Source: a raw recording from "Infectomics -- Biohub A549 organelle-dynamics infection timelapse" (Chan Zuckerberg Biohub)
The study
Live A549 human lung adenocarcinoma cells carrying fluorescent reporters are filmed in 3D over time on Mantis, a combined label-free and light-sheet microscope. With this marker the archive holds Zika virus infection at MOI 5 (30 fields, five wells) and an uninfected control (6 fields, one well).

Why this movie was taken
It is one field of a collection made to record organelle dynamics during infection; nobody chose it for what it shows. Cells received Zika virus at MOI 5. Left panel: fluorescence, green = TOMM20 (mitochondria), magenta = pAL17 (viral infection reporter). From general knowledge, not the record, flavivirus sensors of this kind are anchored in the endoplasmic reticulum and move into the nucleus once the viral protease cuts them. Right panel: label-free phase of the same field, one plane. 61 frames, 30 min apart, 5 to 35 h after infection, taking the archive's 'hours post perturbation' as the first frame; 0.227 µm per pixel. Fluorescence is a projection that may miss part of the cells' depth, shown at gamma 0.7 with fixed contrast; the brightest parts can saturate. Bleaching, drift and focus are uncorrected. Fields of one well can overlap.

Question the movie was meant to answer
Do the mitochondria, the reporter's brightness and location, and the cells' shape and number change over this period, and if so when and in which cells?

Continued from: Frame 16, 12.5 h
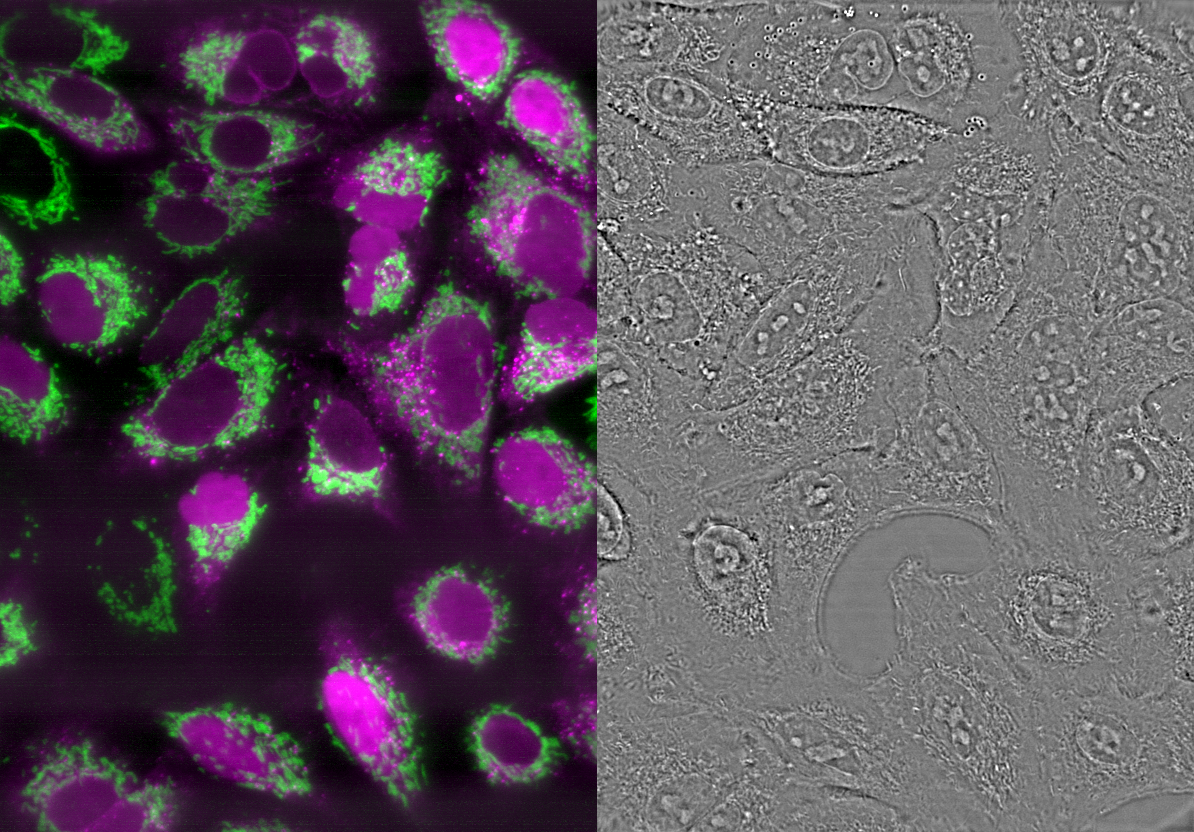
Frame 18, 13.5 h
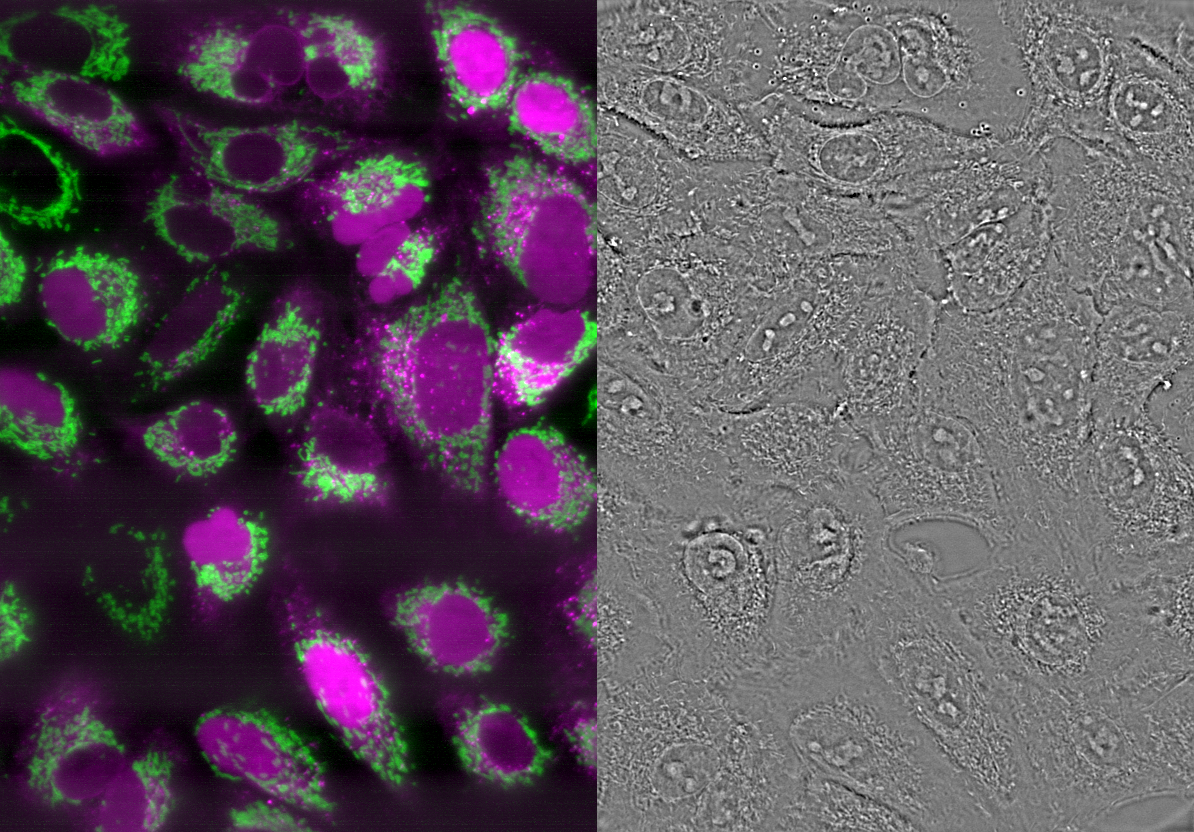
A third cell has now divided, showing that the exposed population is still cycling at a normal pace. The cell up and left of the gap was flat with a large intact nucleus at 12.5 h. By 13.0 h it has pulled in its margins onto retraction fibres, and its mitochondria surround a small, reporter-poor core, probably chromatin after nuclear envelope breakdown. By 13.5 h two flattened daughters each have a ring of short mitochondria around a weakly pAL17-filled nucleus, so segregation, furrowing and respreading took less than an hour.

The three brightest nuclei now hold more than three times the signal of their perinuclear pools. The lower cell's nucleus brightened by about a third within this hour and is reaching the top of the recorded range, so further gain there may be hidden. These cells have probably cleaved much of their reporter, yet their mitochondria have not collapsed or swollen.

The low-pAL17 cell left of the gap stays compact with a nucleolus, and its upper edge carries bleb-like bumps; contraction or early stress could explain them. Lamellae have closed most of the gap, leaving a small oval opening.

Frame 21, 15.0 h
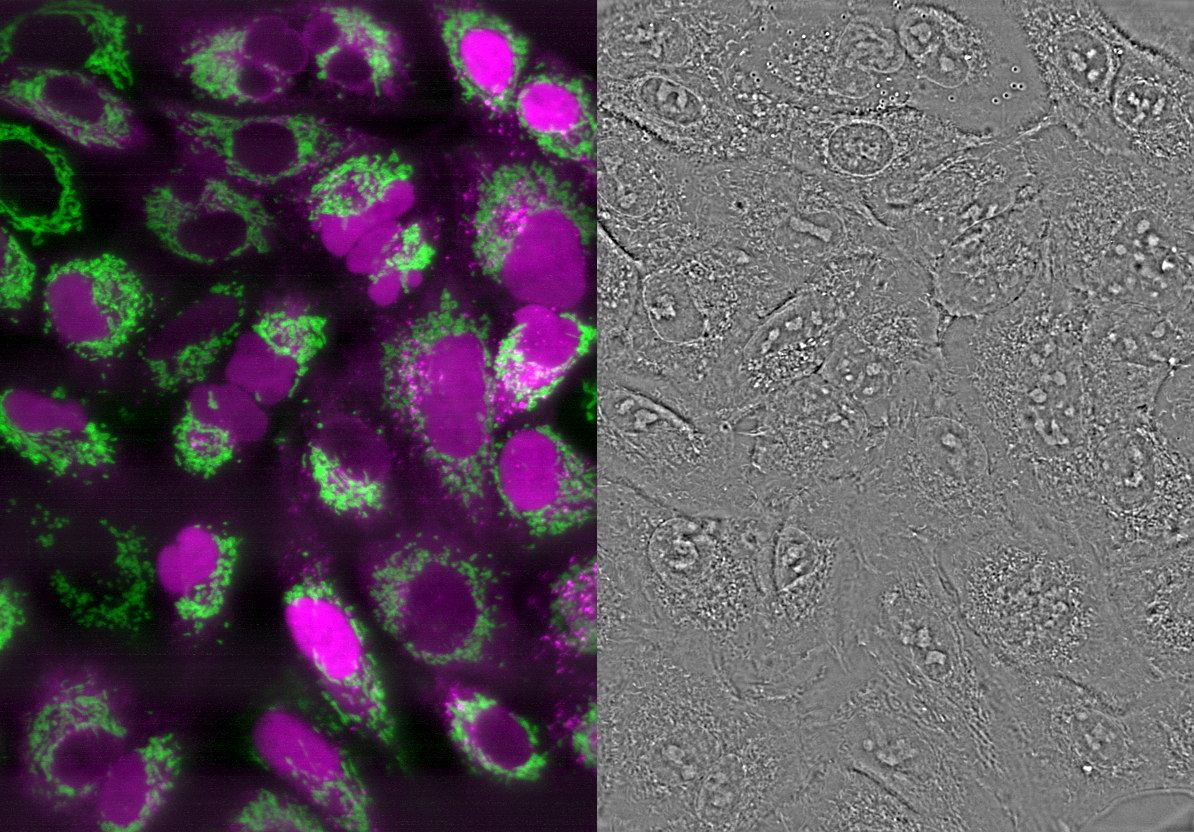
Reporter relocation is now widespread though uneven. The upper-right pair and the lower bright cell hold about four times more pAL17 in the nucleus than in the perinuclear pool, and about half of the cells sampled exceed twofold or approach it. No uninfected cell sampled at this age does; their nuclei stay near half the pool. Viral protease activity is therefore the likeliest reading. Cells toward the upper left, and a compact cell in the centre, keep reporter around the nucleus, so infection is advancing cell by cell. In the cell on the right edge with a strong pool, the nucleus has just overtaken it.

The third pair of daughters has returned to interphase: their nuclei enlarge, refill with pAL17 and come to lie side by side, while most mitochondria gather on the outer sides.

The cell that lined the right side of the gap is probably entering mitosis. Its nuclear pAL17 is retained through 14.5 h, then falls by 15.0 h to near the cytoplasmic level as the clear zone inside its mitochondrial ring widens. Loss of nuclear retention at envelope breakdown would explain this.

Neighbours seal the gap by 14.0 h. The low-pAL17 cell to its left loses its blebs and flattens, favouring transient contraction over early stress. Mitochondria remain threads and short rods.

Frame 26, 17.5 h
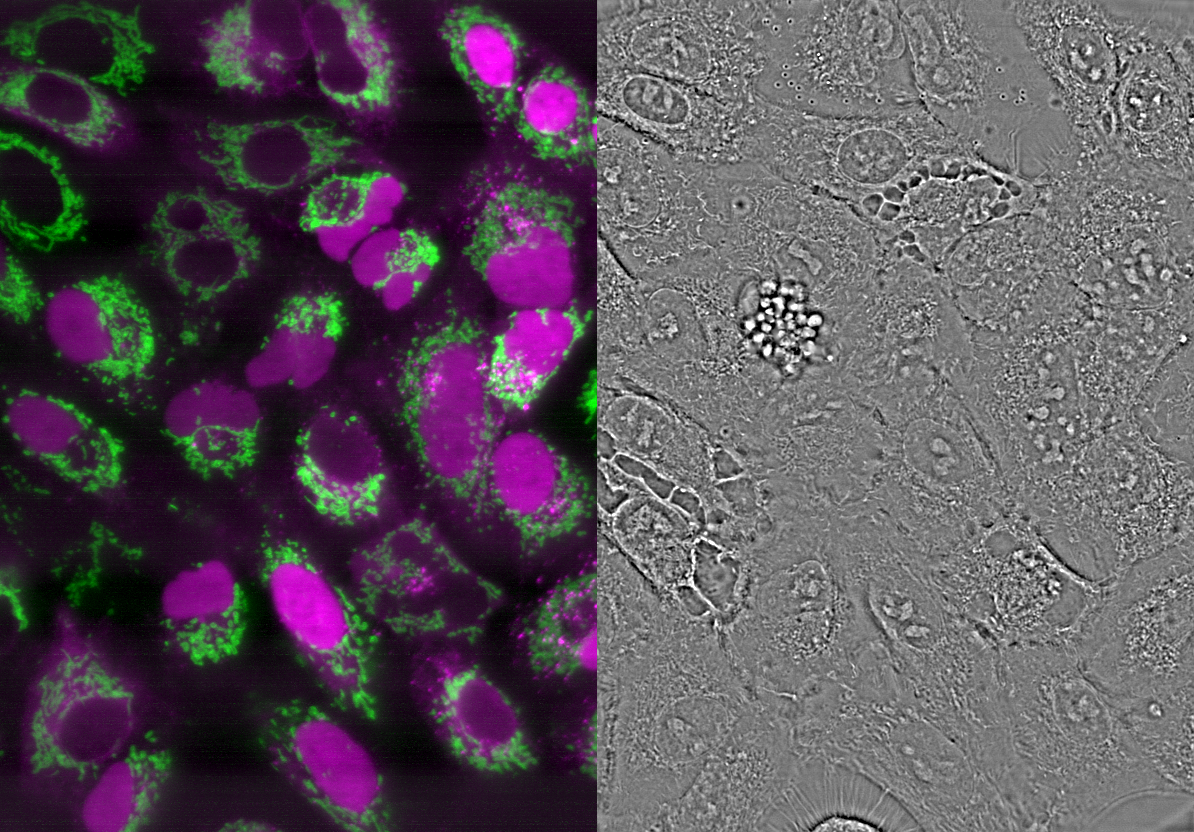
The first clear death occurs, in a neighbour of the third pair of daughters whose pAL17 had already faded to near background. By 16.5 h it has contracted sharply, by 17.0 h it has broken into a cluster of blebs, and its TOMM20-labelled network is reduced to specks. This resembles apoptosis, but with so little reporter its infection status cannot be read.

Meanwhile, a new structure appears beside lobed nuclei. In one third-pair daughter from 15.5 h, and in a daughter of the former ring cell by 16.5 h, mitochondria form a ring around a clear zone pressed against a pAL17-filled nucleus. A juxtanuclear viral factory would do this; a centrosome-centred rearrangement after division is the alternative.

The low-pAL17 cell left of the former gap contracts from 16.0 h, opening chambers between the fibres still holding its margin. The same former ring daughter shows similar edge chambers by 17.0 h, with its mitochondria packed tighter.

The cell that lost nuclear retention at 15.0 h has produced no daughters. pAL17 clusters and mitochondria invaded the nuclear area by 16.5 h, leaving several clear zones inside an angular, shrinking cell; slow or failed mitosis is possible.

The right-edge cell's nucleus now clearly outshines its shrinking pool, continuing its conversion.

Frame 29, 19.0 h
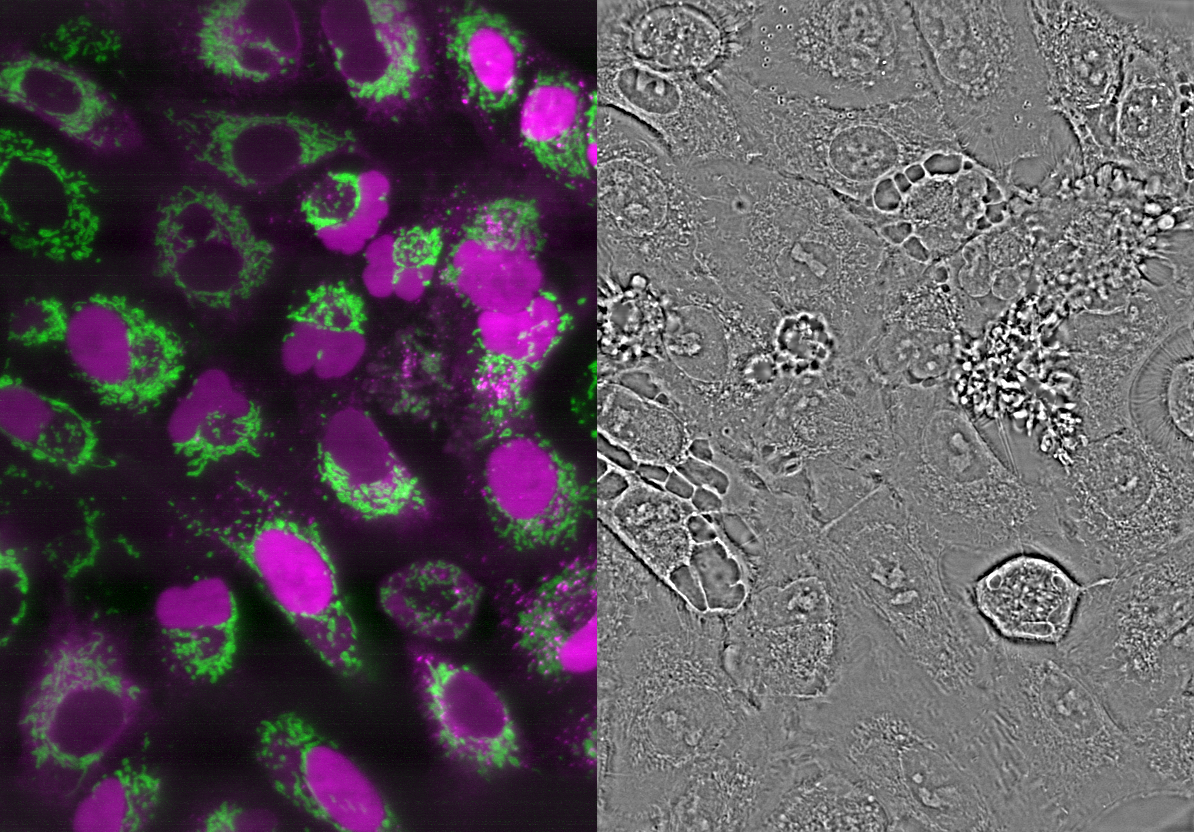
Death now reaches cells that carry nuclear pAL17, and it takes the family that divided first. The lower daughter of the first division had an intact, elongated nucleus with several round nucleoli at 17.5 h. By 18.0 h it has contracted, blebbed all over and lost its nuclear pAL17, and by 19.0 h its mitochondria are faint scraps. So rapid a collapse suggests apoptosis, probably followed by membrane failure. Its sister, just above, blebs by 19.0 h while its shrinking nucleus still retains reporter. A low-pAL17 cell at the left edge blebs too.

Both sisters had gained nuclear pAL17 about threefold since 10 h, and it came to exceed the perinuclear pool, so probable protease activity preceded these deaths by hours. The brightest nuclei belong to cells that survive with threadlike mitochondria, so brightness does not set the time of death.

The cell without daughters rounds into a taut polygon by 18.5 h, its short mitochondria scattered around reporter-poor zones; mitotic arrest is likely. A top-left cell with almost no pAL17 also rounds onto retraction fibres from 18.0 h, probably in mitosis, while the chambered cells persist.

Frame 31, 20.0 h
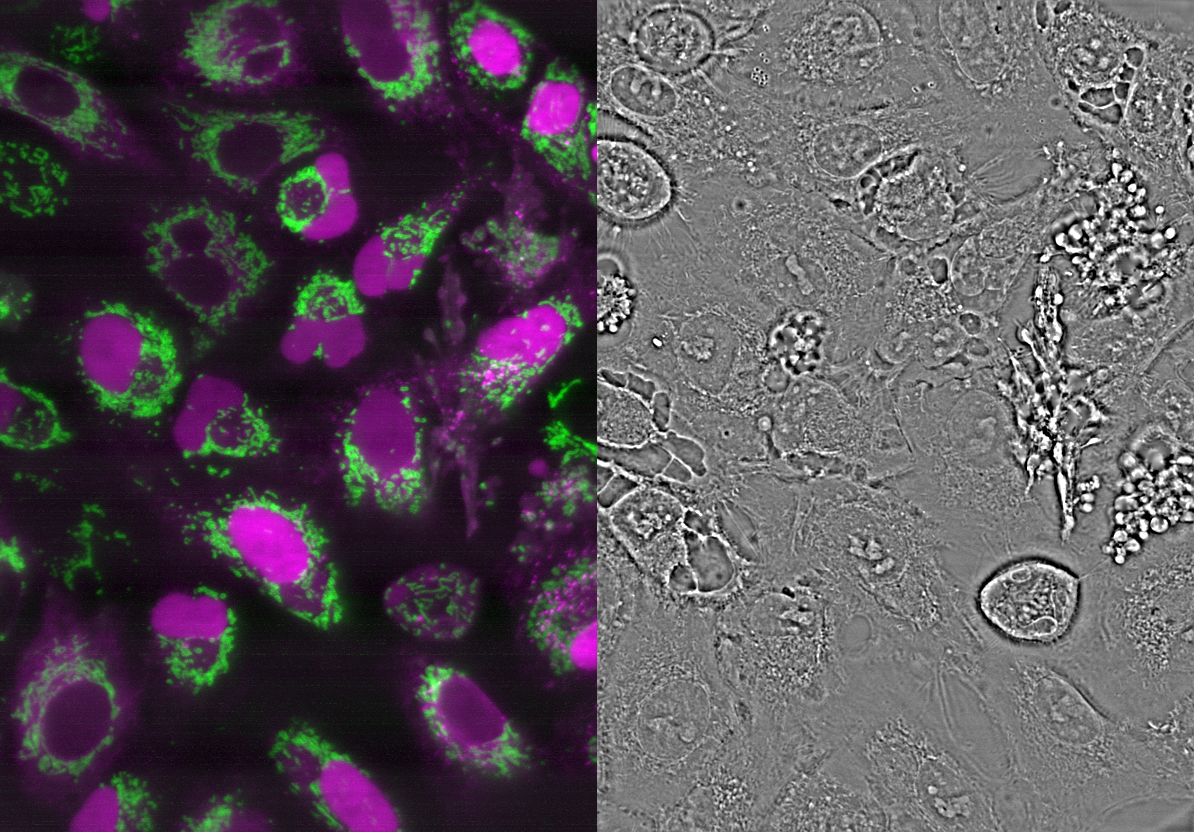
Death advances through the right-hand cluster in a repeatable order: contraction and blebbing first, then loss of the nuclear contents. The upper first-division sister that was blebbing loses its nuclear pAL17 by 19.5 h. The large cell just below the cluster, still spread with a filled nucleus at 19.0 h, shrinks and blebs by 19.5 h and has lost its nuclear pAL17 by 20.0 h, leaving large round blebs and mitochondrial scraps. Apoptosis followed by membrane rupture would explain this, and shared infection or signals from dying neighbours could explain the clustering, but neither is shown.

This cell's nucleus had gone from below its perinuclear pool at 9 h to about four times it by 19 h. It therefore died roughly seven hours after its reporter began to convert, fitting a late effect of infection. The cell between these deaths survives with a bright nucleus, a reduced perinuclear pool and threadlike mitochondria.

The chambered former ring daughter closes most of its edge chambers, so they do not commit a cell to die. Similar chambers now open beside an upper-right bright cell, possibly early contraction. A low-pAL17 left-edge cell also rounds, its mitochondria short and scattered; mitosis or stress is possible. The polygonal cell and the top-left cell stay rounded and undivided.

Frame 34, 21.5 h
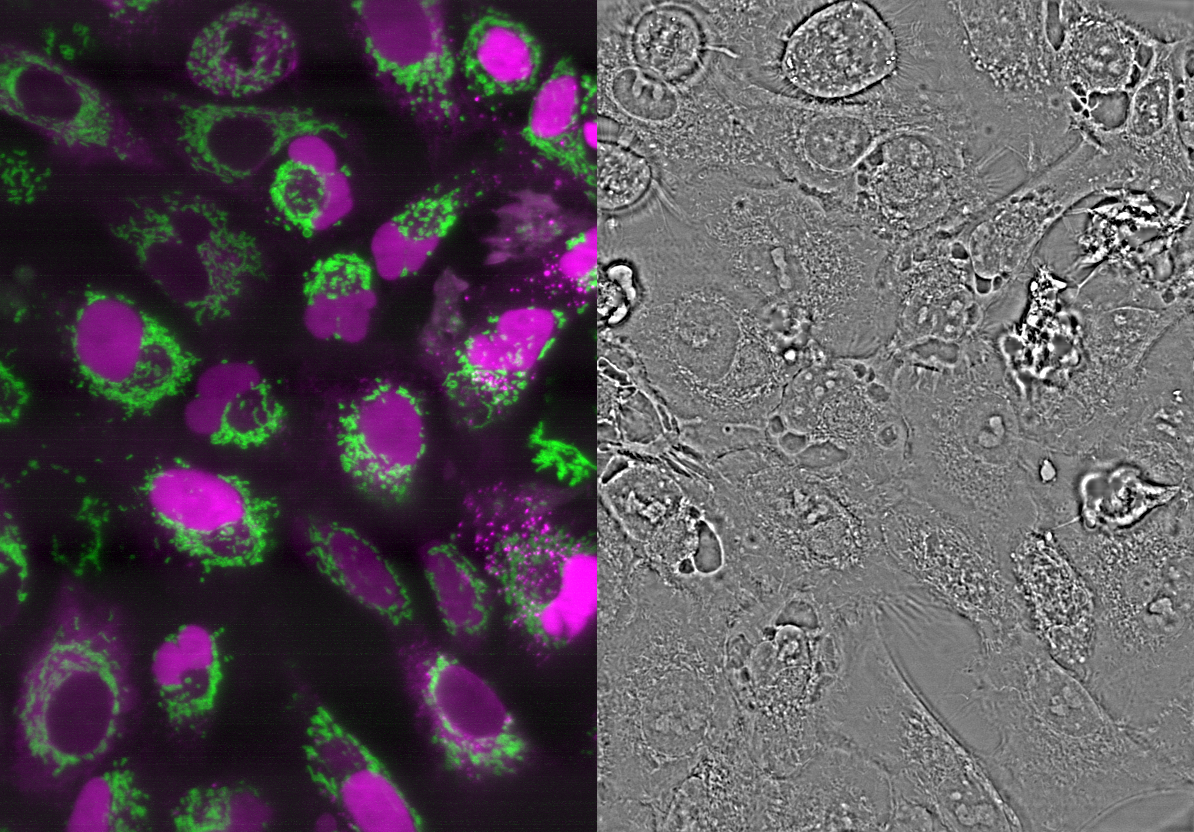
The polygonal cell finally divides. By 20.5 h it has split into two small rounded daughters, and by 21.0 h both have flattened into elongated cells whose nuclei refill with pAL17. Some five and a half hours passed since its nucleus stopped retaining reporter, against about one in the earlier divisions. A prolonged spindle checkpoint delay is probable. Infection could cause it: in other cells Zika produces extra centriolar foci and multipolar spindles (PMC5303270). The top-left low-pAL17 cell is also still rounded, after more than three hours. A top cell, spread until 21.0 h, rounds onto retraction fibres by 21.5 h with scattered mitochondria, probably entering mitosis.

In the lower bright cell, mitochondria gather around a widening clear zone beside the nucleus. Several cells above already show such zones against lobed nuclei, with pAL17 mainly nuclear. In other work on A549 cells, Zika replication vesicles and modified ER cluster on one side of the nucleus, inside a vimentin cage (PMC13288479). This pattern therefore strengthens the case for infection, though crowding and repolarization remain possible.

The compact central cell, perinuclear until 18 h, has started to convert, its nucleus now exceeding the pool. The dead cells shrink into compact remnants, while the bright survivor between them keeps its threadlike mitochondria.

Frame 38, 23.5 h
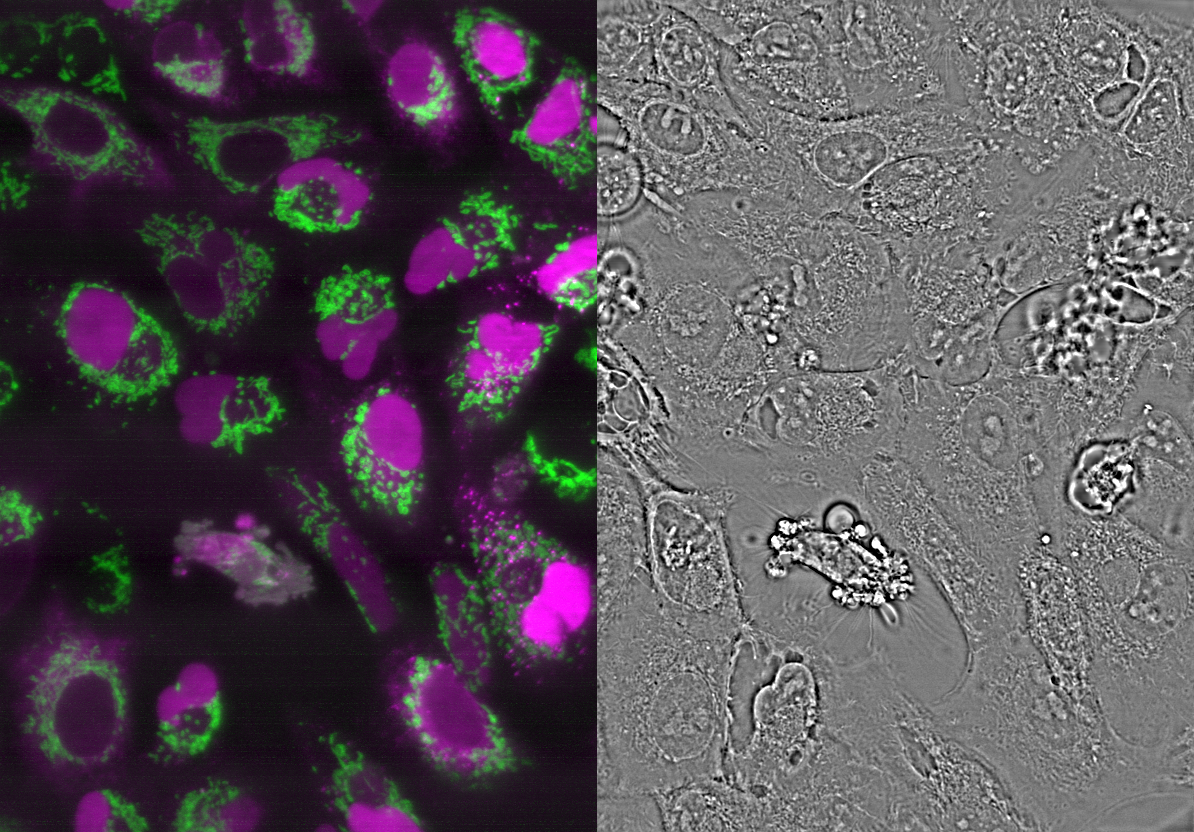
Death now takes the lower bright cell, the first to collapse after showing both a bright pAL17 nucleus and a mitochondria-rimmed clear zone. At 22.5 h its nucleus and mitochondria were intact; by 23.0 h it has contracted and blebbed, its pAL17 shifting into blebs. By 23.5 h both reporters are mixed through one flattened remnant, with open space around it, so its compartments have broken down although much of the protein is still held. The abrupt collapse resembles apoptosis. Late viral cytopathology is plausible, because nuclear pAL17 and a juxtanuclear factory-like zone came first, but one death does not prove the cause.

Several surviving lobed-nucleus cells keep their clear zones, and a cell at the lower right edge, whose nucleus is the brightest here, shows a large one denting its nucleus. The central one develops deeper lobes, and many of its mitochondria look like short rods or small rings, possibly a stress response. The bright survivor's nucleus also becomes notched.

Division continues alongside. The rounded top cell has two daughters by 22.0 h. So does the top-left low-pAL17 cell, after about four hours rounded, so slow mitosis is not confined to one cell. The top cell's right-hand neighbour rounds at 22.0 h and probably divides by 22.5 h, one apparent daughter lying at the field edge.

